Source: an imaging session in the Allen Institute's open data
# Fast motion quiets one sheet of visual cortex and is signalled best by the sheet above it

A strong moving pattern is expected to excite the visual cortex. In this mouse, fast-drifting stripes did the opposite to a dense sheet of neurons 280 µm below the surface. These cells were busy while the screen was plain grey, and three quarters of them became quieter when the stripes appeared. Only 40 µm higher lay the cells that signalled fast motion best. And when a fast pattern began or a slow one ended, activity fell abruptly and the whole patch of cortex tended to ring about four times a second.

Together these observations describe a circuit that is already working before a stimulus arrives. The stripes mostly redistributed its activity, and could take away more than they added.

## The circuit and the experiment

Primary visual cortex receives the eye's signals through the thalamus. Thalamic axons end most densely in layer 4, which drives layers 2 and 3 above it. The same axons excite inhibitory neurons, so every stimulus delivers both a push and a brake. Many cortical cells prefer stripes of one orientation, drifting in one direction.

The mouse was a four-month-old male whose neurons, excitatory and inhibitory alike, made the calcium indicator jGCaMP8s, tethered to ribosomes to concentrate it in cell bodies. A two-photon microscope followed 2,802 neurons for 63 minutes, about 11 times a second, in eight planes 400 µm wide and 50 to 320 µm deep. The top plane had the sparse cells of layer 1. Small, tightly packed cell bodies at 240 and 280 µm suggest layer 4 or its upper border, but no marker confirms this.

The mouse watched drifting stripes, called gratings, with no task. Each lasted two seconds, moved in one of eight directions and was followed by one second of grey. One block varied contrast from 5 to 80% at a drift rate of one cycle per second (1 Hz). Another varied drift rate from 1 to 15 Hz at 80% contrast. Both were repeated after six minutes of grey. Among the 1,120 trials were 28 on which the screen stayed grey, and these define the grey level used below. "Fast" means 8 or 15 Hz. Activity is the fractional rise in fluorescence (ΔF/F) above a cell's quietest moments. No running or pupil measurements were available.

## 1. Fast gratings suppress the cells that are active on grey

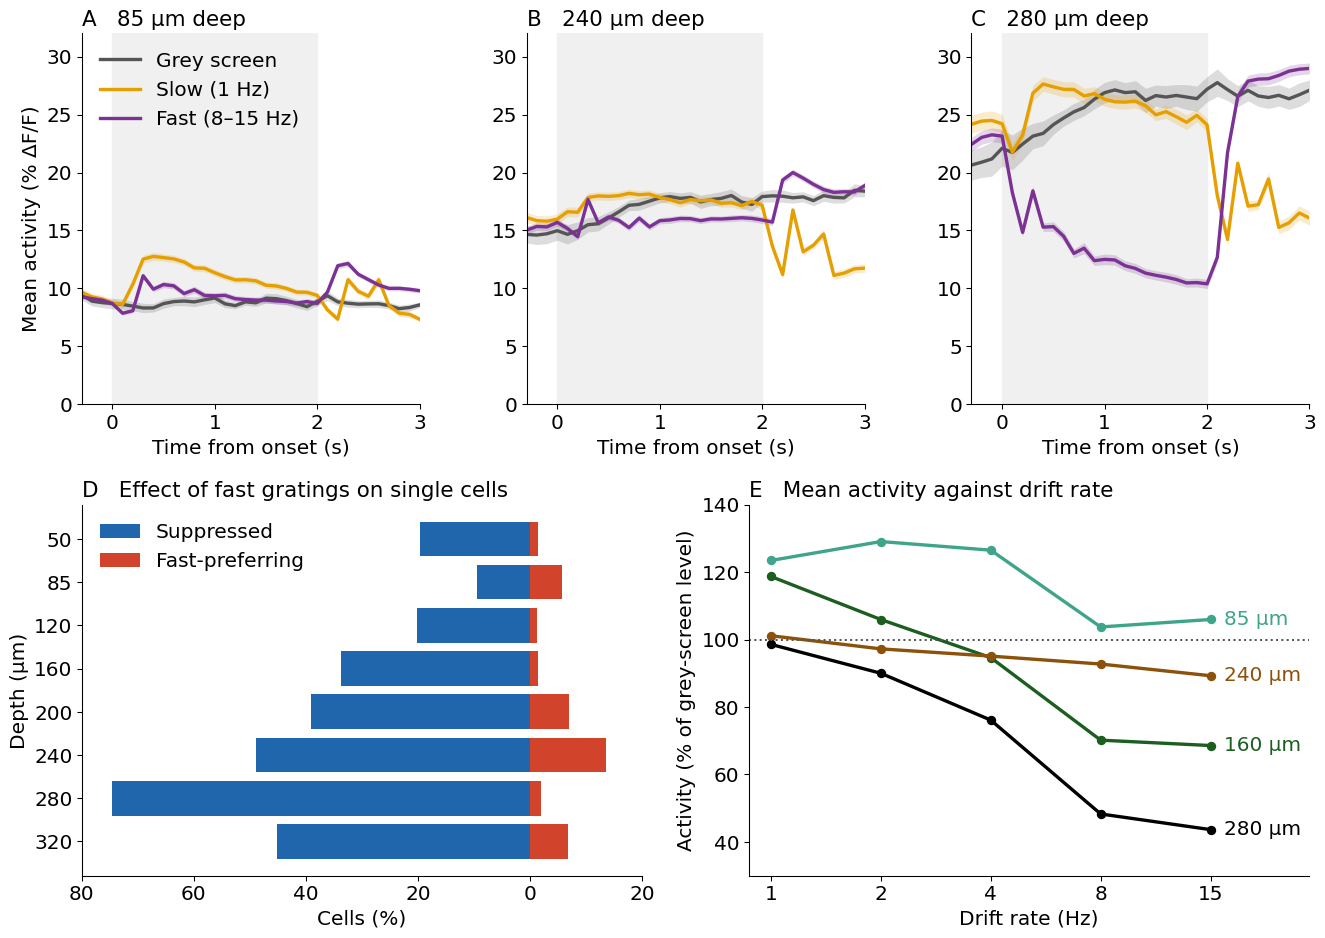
*A–C: mean activity at three depths; shading marks the grating. The grey trace climbs at first as cells recover from the preceding grating. D: cells suppressed by fast gratings, or preferring them. E: activity relative to grey.*

On a grey screen, the deeper cells were far from silent. During the six-minute pause, a typical cell at 280 µm produced 7.7 calcium transients a minute, against 2.7 at 85 µm.

Fast gratings pushed 40% of all neurons significantly below their grey level, where chance would give under 1%. The proportion climbed from 9% at 85 µm to 75% at 280 µm, then fell to 45% at 320 µm. At 280 µm, mean activity dropped to 46% of the grey level, and firing estimated from it dropped to 28%. The sheet was below its grey average on every one of the 218 fast trials. All eight directions suppressed it, and the effect was as strong late in the session as early.

Drift rate was what mattered. In the same blocks and at the same contrast, 1 Hz gratings left this sheet at 99% of its grey level, and 4 Hz gratings at 76%. Slow and fast gratings also had opposite aftermaths. When a 15 Hz grating ended, estimated firing briefly rebounded to twice the grey level. When a 1 Hz grating ended, activity sank to 63% of it.

The suppression belongs to the cell bodies. It appeared in 80% of the sheet's cells with no correction for the glow of surrounding tissue, and in about half when that glow was subtracted in full. The depth gradient, however, partly reflects which cells had activity to lose. Among the quarter of neurons most active on grey, 87% were suppressed at 280 µm and 74% at 160 µm, though only about 45% at 85–120 µm. The deep sheet's abundance of such cells accounts for about half of its extra suppression.

In anaesthetised mice, the cortex prefers slower drift than its thalamic input does (Camillo et al., 2020). Simply failing to follow a fast input would leave cells at their grey level, though, and these fell well below it. A plausible mechanism is that fast input still recruits inhibition after it has stopped exciting most cells. Alternatively, fast gratings may shut off a steady thalamic drive that sustains the activity on grey. This recording cannot separate the two.

## 2. A band just above signals fast motion best

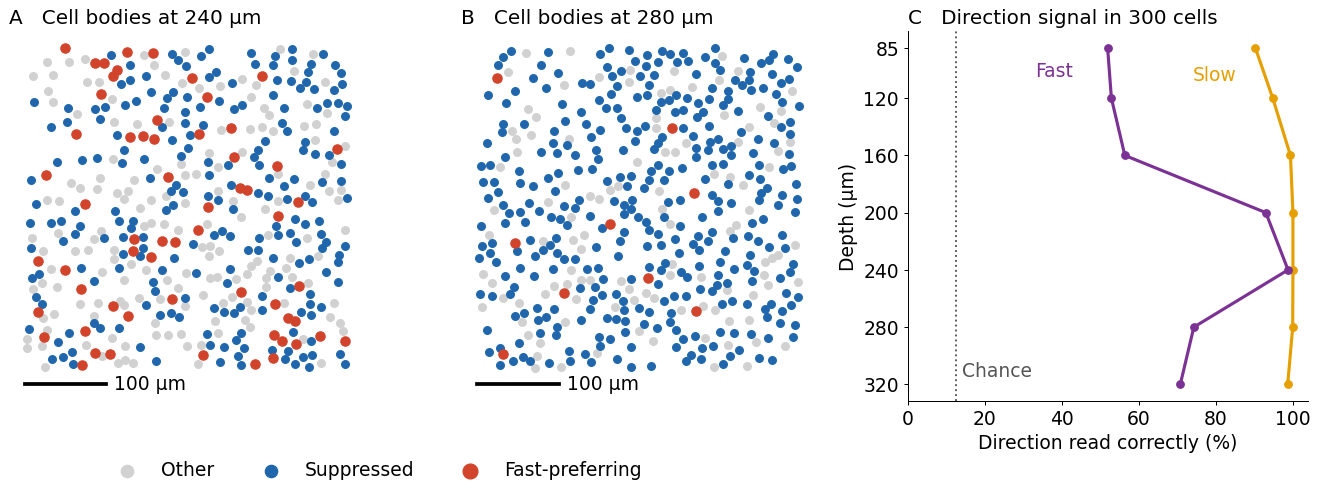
*A, B: neurons in two planes 40 µm apart. C: how often equal numbers of cells at each depth identify the direction of a single grating.*

Only 148 neurons, 5% of the total, responded more to fast gratings than to both grey and 1 Hz gratings. They made up 1.5% of cells at 160 µm, 7% at 200 µm, 14% at 240 µm, just 2% at 280 µm and 7% again at 320 µm. A few more, with mostly weak responses, lay at 85 µm. At 240 µm these cells averaged 42% ΔF/F during fast gratings, against 14% during slow ones and 8% on grey. They were scattered across the plane among suppressed neighbours, so the plane's average barely moved and concealed both groups.

The preference was durable: at least 95% of cells that favoured fast over slow gratings in one block did so in the other. The boundary also held when each cell was allowed its best direction. Some fast grating excited 37% of cells at 200 µm and 43% at 240 µm, but only 10% at 280 µm. At 320 µm the share recovered to 34%, so the suppressed sheet lay between two more responsive depths.

The band at 200–240 µm was unusually informative. Three hundred cells at 240 µm identified the direction of a fast grating on 99% of trials, judged on the half of the session not used to learn their preferences. The same number scored 93% at 200 µm, 71–74% at 280–320 µm and 52–56% between 85 and 160 µm. Chance is 12.5%. The two deepest planes reached about 90% once fluctuations shared among their cells were discounted. The upper planes mainly confused opposite directions, and still identified the axis of motion on over 80% of trials.

Part of the band's advantage was general, since small groups of its cells were also the best at signalling slow gratings. But part was specific to speed. Thirty cells at 240 µm matched 300 at 120–160 µm on slow gratings, at about 94%, yet beat them on fast ones by 82% to about 55%.

Nine in ten fast-preferring cells distinguished among the gratings' directions, but most responded to both directions along one axis. Among all tuned cells that a fast grating excited, 34% favoured one direction threefold over its opposite. For slow gratings the figure was 58%.

One guess is that a fast-following thalamic pathway ends at this depth. The band might also help to suppress the sheet beneath it. On repeats of the same fast grating, stronger activity in the deep fast-preferring cells went with weaker activity in the suppressed sheet (correlation −0.27). That link is modest, and a common input would produce it too.

## 3. The circuit rings when slow motion ends or fast motion begins

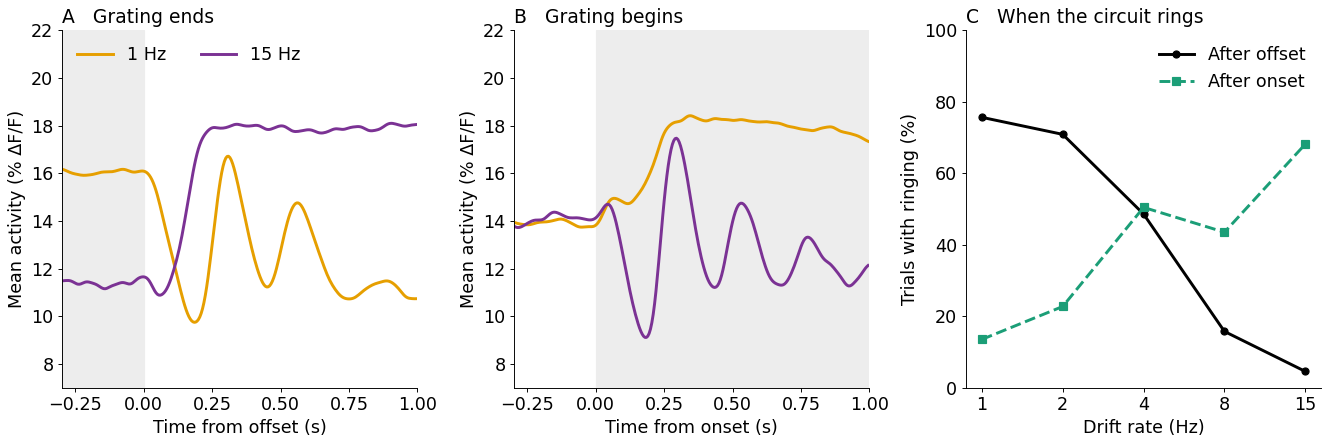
*A, B: mean activity of all cells as a grating ends or begins; shading marks the grating. C: trials on which 3–6 Hz fluctuations exceeded the level reached 5% of the time on prolonged grey.*

When a slow, high-contrast grating vanished, activity did not fade smoothly. It plunged to a trough at 0.19 seconds, then surged at about 0.3 and 0.56 seconds, and weakly near 0.9 seconds. The start of a 15 Hz grating produced nearly the same sequence: a trough at 0.19 seconds, then peaks at about 0.3, 0.54 and 0.78 seconds.

Slow and fast gratings were mirror images. A 1 Hz grating set off ringing at its end on 76% of trials and at its start on 14%. A 15 Hz grating did so at its start on 68% and at its end on 5%. Ringing after slow gratings grew with contrast, from 3% of trials at the faintest to 70% at the strongest. A sudden change on the screen was therefore not enough. The effective changes began with a fall in activity, which may be either the rhythm's trigger or simply its first phase.

A fall was not enough either. The end of a 20% contrast grating lowered activity nearly as much as the end of an 80% one, yet rang on only 15% of trials. Gratings at 8 Hz suppressed the deep sheet almost as much as those at 15 Hz, yet rang at onset on only 44% of trials. Gratings at 4 Hz rang at either end about half the time.

The rhythm was the brain's own. It ran at about 3.5 Hz after slow gratings, 5.0 Hz during 4 Hz gratings, 5.3 Hz during 8 Hz gratings and 3.9 Hz during 15 Hz gratings. Because the planes were sampled in a staggered order, these rates can be told apart from a stroboscopic beat between stimulus and microscope. On the first surge after a slow grating, 70% of neurons brightened and 2% dimmed, with the same sign at every depth. Tissue movement should brighten some cells and dim others. Nor did ringing explain the sustained suppression, which was at least as deep on fast trials without it.

A small set of cells did most of their responding in this aftermath. These 169 neurons, 6% of the population, were more active just after slow gratings than during them. In the later half of the session they reached 28% ΔF/F on trials that rang and 15% on trials that did not. What looks like a response to a stimulus disappearing may thus be, in large part, participation in a network rhythm.

Visually evoked 3–5 Hz oscillations are known from intracellular recordings in awake mice (Einstein et al., 2017). They have been tied to the loop between thalamus and cortex (Nestvogel and McCormick, 2022), although their origin is debated. One possible explanation here is that a sudden loss of drive hyperpolarises thalamic cells, which then fire repeated rebound bursts. Familiarity with a stimulus promotes a similar rhythm (Gao et al., 2021). Here, ringing already followed 64% of strong slow gratings in the first block, and 70–77% in later ones, though the mouse may have seen such gratings before.

## 4. A scattered group of cells marks a state in which ringing fails

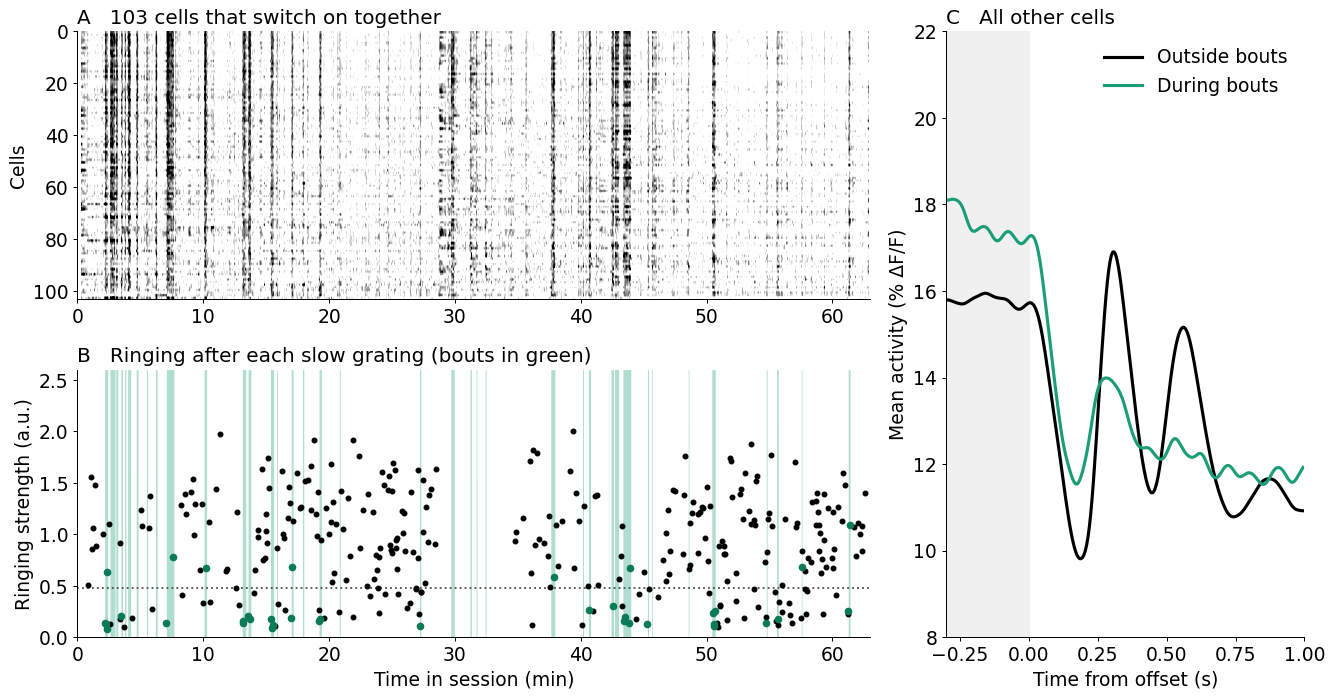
*A: the group's activity through the session; darker is stronger. B: ringing after each strong slow grating, with the threshold dotted. C: the remaining neurons at grating offset.*

A group of 103 neurons, spread over all depths and the whole field, switched on together in 38 bouts. A typical bout lasted eight seconds and nearly tripled their activity. Bouts filled 11% of the session, mostly in the contrast blocks, and occurred on the grey screen too. There, members picked out from the grating trials alone correlated with each other at 0.26, against 0.04 for other pairs. The group's cells were only weakly tuned to direction, and two thirds were suppressed by fast gratings.

During bouts, the end of a strong slow grating set off ringing on 8 of 37 trials (22%). Outside bouts it did so on 235 of 299 (79%). The initial dip and a small first surge survived, but the later beats were lost. Sliding the bouts to other times in the session never produced so little ringing. A bout already under way before the grating began also predicted the failure.

The bouts probably mark arousal or running, which would depolarise thalamic cells and keep them from bursting. This is a guess, since behaviour was not measured, and Einstein and colleagues found their oscillation about equally likely at high and low arousal. The group may include VIP interneurons, which are known to be active during running and suppressed by strong gratings (see Millman et al., 2020). Whatever the state is, the deep suppression appeared both in and out of it. Fast gratings roughly halved the deep sheet's activity outside bouts, and cut it by 40% within them, although only seven fast trials fell there.

## 5. Contrast changes which cells fire more than how much the population fires

Over a sixteenfold range of contrast, mean activity across all neurons stayed between 103% and 112% of the grey level, or 111% and 122% of the grey trials within the contrast blocks themselves. The upper planes, down to 160 µm, did respond, peaking at 138% of the grey level at 40% contrast. The three deepest planes together stayed between 93% and 103%.

Beneath this flat average, cells traded places. About 32% were significantly more active at contrasts of 20% or less than at 80%, and 20% showed the reverse. The former were mainly suppressed by strong gratings: together they sat near their grey level at low contrast and at 56% of it at the highest. But among cells that a grating excited, about 30% peaked at 20% contrast or below, and roughly seven in ten of those kept their preference over 80% contrast in the other block.

Even 5% contrast, which raised mean activity by about a tenth at most, let the population identify direction on more than nine trials in ten when its best-tuned cells counted most. A nearly unchanged total can therefore conceal a reliable signal of direction.

The probable mechanism is inhibition that grows with excitation and holds the total in check. Millman et al. (2020) found that VIP interneurons favour low contrast and somatostatin interneurons high contrast, which could hand activity from one set of cells to another. They found low-contrast preference most common in layer 2/3. This mouse went the other way: about 23% of excited cells peaked at low contrast at 85 µm, and 38% at 280 µm, though fewer again at 320 µm. Differences in running, or in the cell types sampled, might explain the disagreement.

## 6. Preferences are stable, and similar cells fluctuate together

Of the 1,497 neurons most clearly tuned to strong slow gratings in the first half of the session, 75% had the same best direction, out of eight, in the second half, about half an hour later. Another 8% switched to the opposite direction along the same axis. Trials divided without regard to time agreed in 81% of cells, so most apparent change was trial-to-trial noise. The remaining six points need not be real drift in tuning, because the focal planes also crept by 4.5–7.5 µm.

There was no sign of an orientation map. Pairs of tuned cells shared an axis 25% of the time, the chance rate, whether they lay 25–50 µm or more than 200 µm apart.

Trial-to-trial fluctuations were only weakly shared, with a mean pairwise correlation of 0.04. The strongest common pattern accounted for 6% of the variability. Cells preferring the same direction correlated at 0.061, against 0.033 for cells with perpendicular preferences. The same ordering held on prolonged grey, at 0.042 against 0.026. This fits the established tendency of similarly tuned neurons to connect, though shared input would look the same.

## 7. Activity is brief and concentrated in few cells at a time

The median neuron produced 6.6 detectable transients a minute, and the middle 80% of cells ranged from 2.3 to 11.8. A typical transient rose by about 60% ΔF/F and was 0.4 seconds wide at half height. These events probably reflect short bursts, with many single spikes going unseen.

On any one grey trial, the most active tenth of the neurons supplied 60% of the estimated firing. Its members kept changing, so over all grey trials the busiest tenth supplied only 35%. Strong slow gratings hardly changed the single-trial share, at 62%. Fast gratings raised it to 75%, while total estimated firing fell by about 40%. Fast motion thus produced a sparser code, largely by removing background activity while a minority kept firing.

## What this session does and does not establish

The suppression, the fast band and the ringing each appeared in both halves of the session. They nevertheless come from one patch of cortex in one mouse, with one stripe width and one plane per depth. The band could be a general sublayer or a local specialisation, and the mechanisms offered remain hypotheses. Two measurements would be the most telling. Identifying the fast-preferring cells would show whether they are inhibitory. Recording in darkness would show whether the deep sheet's activity on grey is generated internally or is itself a response to a uniformly lit screen.

